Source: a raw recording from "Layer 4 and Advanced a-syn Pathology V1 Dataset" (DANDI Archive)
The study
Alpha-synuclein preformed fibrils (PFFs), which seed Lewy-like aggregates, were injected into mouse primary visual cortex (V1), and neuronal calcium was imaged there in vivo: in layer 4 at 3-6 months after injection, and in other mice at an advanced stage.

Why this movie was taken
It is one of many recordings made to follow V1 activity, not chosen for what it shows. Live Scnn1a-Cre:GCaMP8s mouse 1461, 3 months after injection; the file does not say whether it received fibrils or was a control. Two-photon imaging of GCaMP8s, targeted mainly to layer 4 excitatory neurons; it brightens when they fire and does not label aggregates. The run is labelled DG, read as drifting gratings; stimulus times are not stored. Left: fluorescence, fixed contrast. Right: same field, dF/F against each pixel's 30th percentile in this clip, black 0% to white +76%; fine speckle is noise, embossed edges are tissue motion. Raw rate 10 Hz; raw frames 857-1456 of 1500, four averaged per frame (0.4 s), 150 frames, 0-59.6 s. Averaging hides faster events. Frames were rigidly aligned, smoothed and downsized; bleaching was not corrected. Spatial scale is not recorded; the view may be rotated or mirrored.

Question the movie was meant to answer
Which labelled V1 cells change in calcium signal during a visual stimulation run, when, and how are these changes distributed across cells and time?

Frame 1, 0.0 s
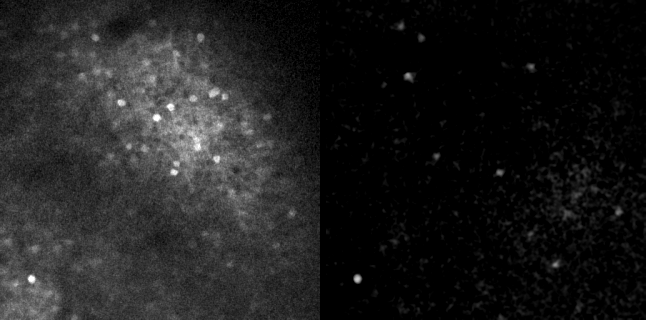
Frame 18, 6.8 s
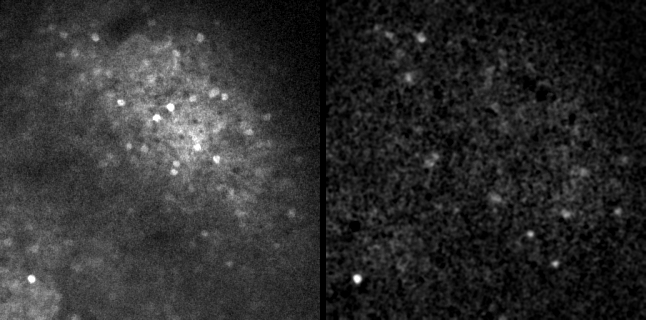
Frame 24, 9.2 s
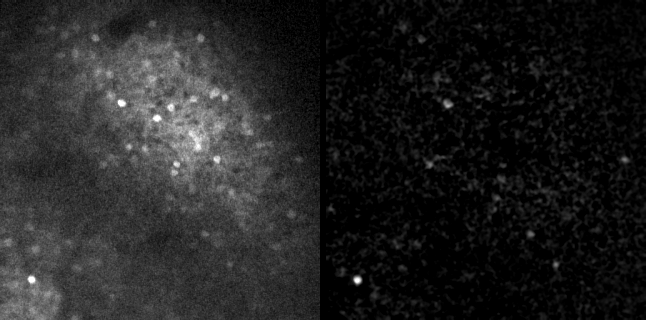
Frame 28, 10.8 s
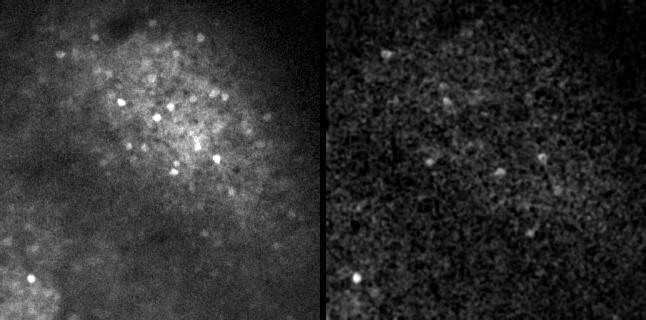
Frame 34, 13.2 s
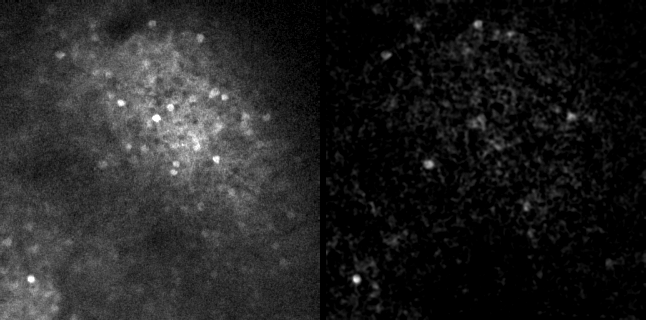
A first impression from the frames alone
One neuron goes from among the brightest in the field to a below-baseline dark disc and back over about 50 s. Seen: the cell is near the dF/F ceiling from 0 s to about 14 s. It then fades over many seconds until it is hardly separable from its patch in raw fluorescence. At 24.4 and 34.4 s it is a soma-sized dark disc while the tissue around it rises, and it is bright again by 47.6 s. Known: GCaMP8s decays in well under a few seconds once spiking stops, so a slow ramp in both directions is not one burst clearing. Inference: firing state, calcium handling or excitability may be changing slowly in one cell, largely unlinked to the 4 s rhythm. Because it was high for so long, its 30th-percentile baseline may still overstate its quiet level. Local axial drift is the main rival.

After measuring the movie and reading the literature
One V1 neuron dims and recovers over a minute
In a living mouse's visual cortex one nerve cell out of 198 glowed brightly, faded to about a third of its signal and came back within a minute while the tissue around it did not follow; slowly changing activity of that cell is the likeliest reason, but it was seen once and not tested.

Three tests that would settle the cause cannot be run: spikes or full 10 Hz data, running and pupil records, and stimulus times. What follows is therefore a measured event with an inferred cause, in one cell of 198 and one cycle.

The cell lies at the edge of a small labelled patch. It begins as the brightest soma detected, loses about two thirds of its surround-corrected signal, passes half of the fall at 16.4 s, reaches its minimum near 30 s, and regains half by 46 s, ending near its starting level. Bright amplitudes were rebuilt from clipped panels and are approximate.

It does not become a dark disc in the tissue. In 0 of 150 frames is it darker than its surround. The black disc belongs to the dF/F panel, whose zero lies above the trough because this cell was bright for so long.

The dimming is local. None of 23 measurable somata within 75 px falls as far (0.64-1.94 of bright contrast, against 0.33), although some fall and three rise. The soma 13 px away is flat. A check of tissue structure first appeared to show the patch leaving and returning with the cell, which would have favoured axial drift. It proved to be a filter halo around the bright soma: with the soma filled in, the return index was 0.002, within the range of windows elsewhere. A 20% mixture of displaced structure would have been seen, a 10% mixture would not. Small drift stays possible at about 5%.

I favour slowly changing activity (about 70%). The indicator half-decays in about 0.2 s, so one burst does not explain a fall of some 15 s. But slow calcium handling (about 20%) would look alike at 0.4 s averaging. The faster ripples do not separate the two: they follow the field early and late, not detectably in the trough, and may be leaked neuropil.

How unusual is it? Of 117 strongly modulated cells among 1,321 detections in six movies, this is the only one with over 90% slow variance; five exceed 80%. The measure was picked after seeing the cell, and its lead shrinks if the frequency limit is raised. Long events are uncommon here: 15 of 198 cells for 5 s or more.

The nearest paper opened, PMC6458908, already shows single cortical neurons drifting over tens of seconds with slow coupling unlike their fast coupling. What remains is one example in layer 4 calcium. A link to fibrils is untestable, since the record gives no treatment label, and no source paper was found.

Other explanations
1. Slow calcium handling or a stressed cell, about 20%. For: smooth ramps, extreme brightness, slowest of 117 strongly modulated cells. Against: centre-to-rim ratio 1.63 is within the others' 1.21-1.82, a coarse test. The fast ripples do not decide it: they correlate with the field both early and late and could be leaked neuropil. Deciding test, not possible here: raw 10 Hz data or spikes.
2. Fibril pathology, about 3%, a subset of rival 1. No treatment or aggregate label; untestable.
3. Small local axial drift, about 5%. For: slow one-way structural drift; 10% mixing would go unseen; the soma's apparent centre moves about 0.4 px in the trough. Against: no returning structural change above background; the centre shift is largely reproduced by dimming the soma over its uneven surround. The blur test is only a proxy, since axial slip replaces structure rather than blurring it, and its source image was clipped.
4. Display: explains the dark disc fully, not the dimming, which is in raw fluorescence (about 1%).
5. Stimulus preference or arousal: included in the 70%. Slow coupling to the whole field is -0.11; stimulus times and behaviour are absent, so neither can be tested.
6. Slow partner cells. Three much dimmer somata also fall and recover by over 1.5 times. The best match, r 0.906, is within the chance range (maxima 0.72-0.91 in 13 time shifts): no evidence of a shared group.
Remaining about 4%: unknown.

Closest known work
Nearest: PMC6458908 (opened, passages). Same: single cortical neurons of awake mice change firing over tens of seconds, differ in how strongly, and may couple differently to the population at slow and fast scales; it cites V1 work with cells tied positively and negatively to arousal. Differs: spikes, prefrontal cortex, recordings of hours. Left as new: one layer 4 calcium example, nothing in kind.
PMC11093384 (opened, passages): visual thalamus firing follows pupil over seconds to minutes; thalamus, not layer 4.
PMC5030095 (opened, passages): locomotion responses of V1 layer 2/3 and 4 cells; not slow single-cell cycles.
PMC8643497 (opened, passages): fibril-seeded cortex, nine months after striatal seeding; isolated transient kinetics unaltered, amplitude larger. Does not test slow cycles.
PMC10060165 (opened, passages): jGCaMP8s kinetics.
PMC5955878 (opened, passages): V1 calcium around absence seizures, a population event.
PMC5766587 (not opened, listed): firing in isolated mouse cortex fluctuates up to tens of seconds.

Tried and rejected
Real darkening below surround: rejected, 0 of 150 frames. Large axial change: rejected after a first structure test was found to be contaminated by the filter halo and was redone. Soma displacement as the cause: the centre shift is mostly explained by dimming. Shared slow group: not above chance. Late ripples as proof of firing: withdrawn. My earlier claim that prolonged activity is common: withdrawn, 15 of 198 for 5 s or more. Finding the cell in other fields of the mouse: no match, with a working positive control. Spliced or repeated frames: none.
Could the excerpt or processing produce it? The four-frame average hides fast events and makes ramps look smoother; the 60 s excerpt cuts both bright phases, so their full length is unknown and its percentile baseline is inflated; the fixed contrast clips the bright phase; rigid alignment cannot correct axial drift. None creates a threefold fall in one soma beside a steady surround. Detections were automatic and uncurated.

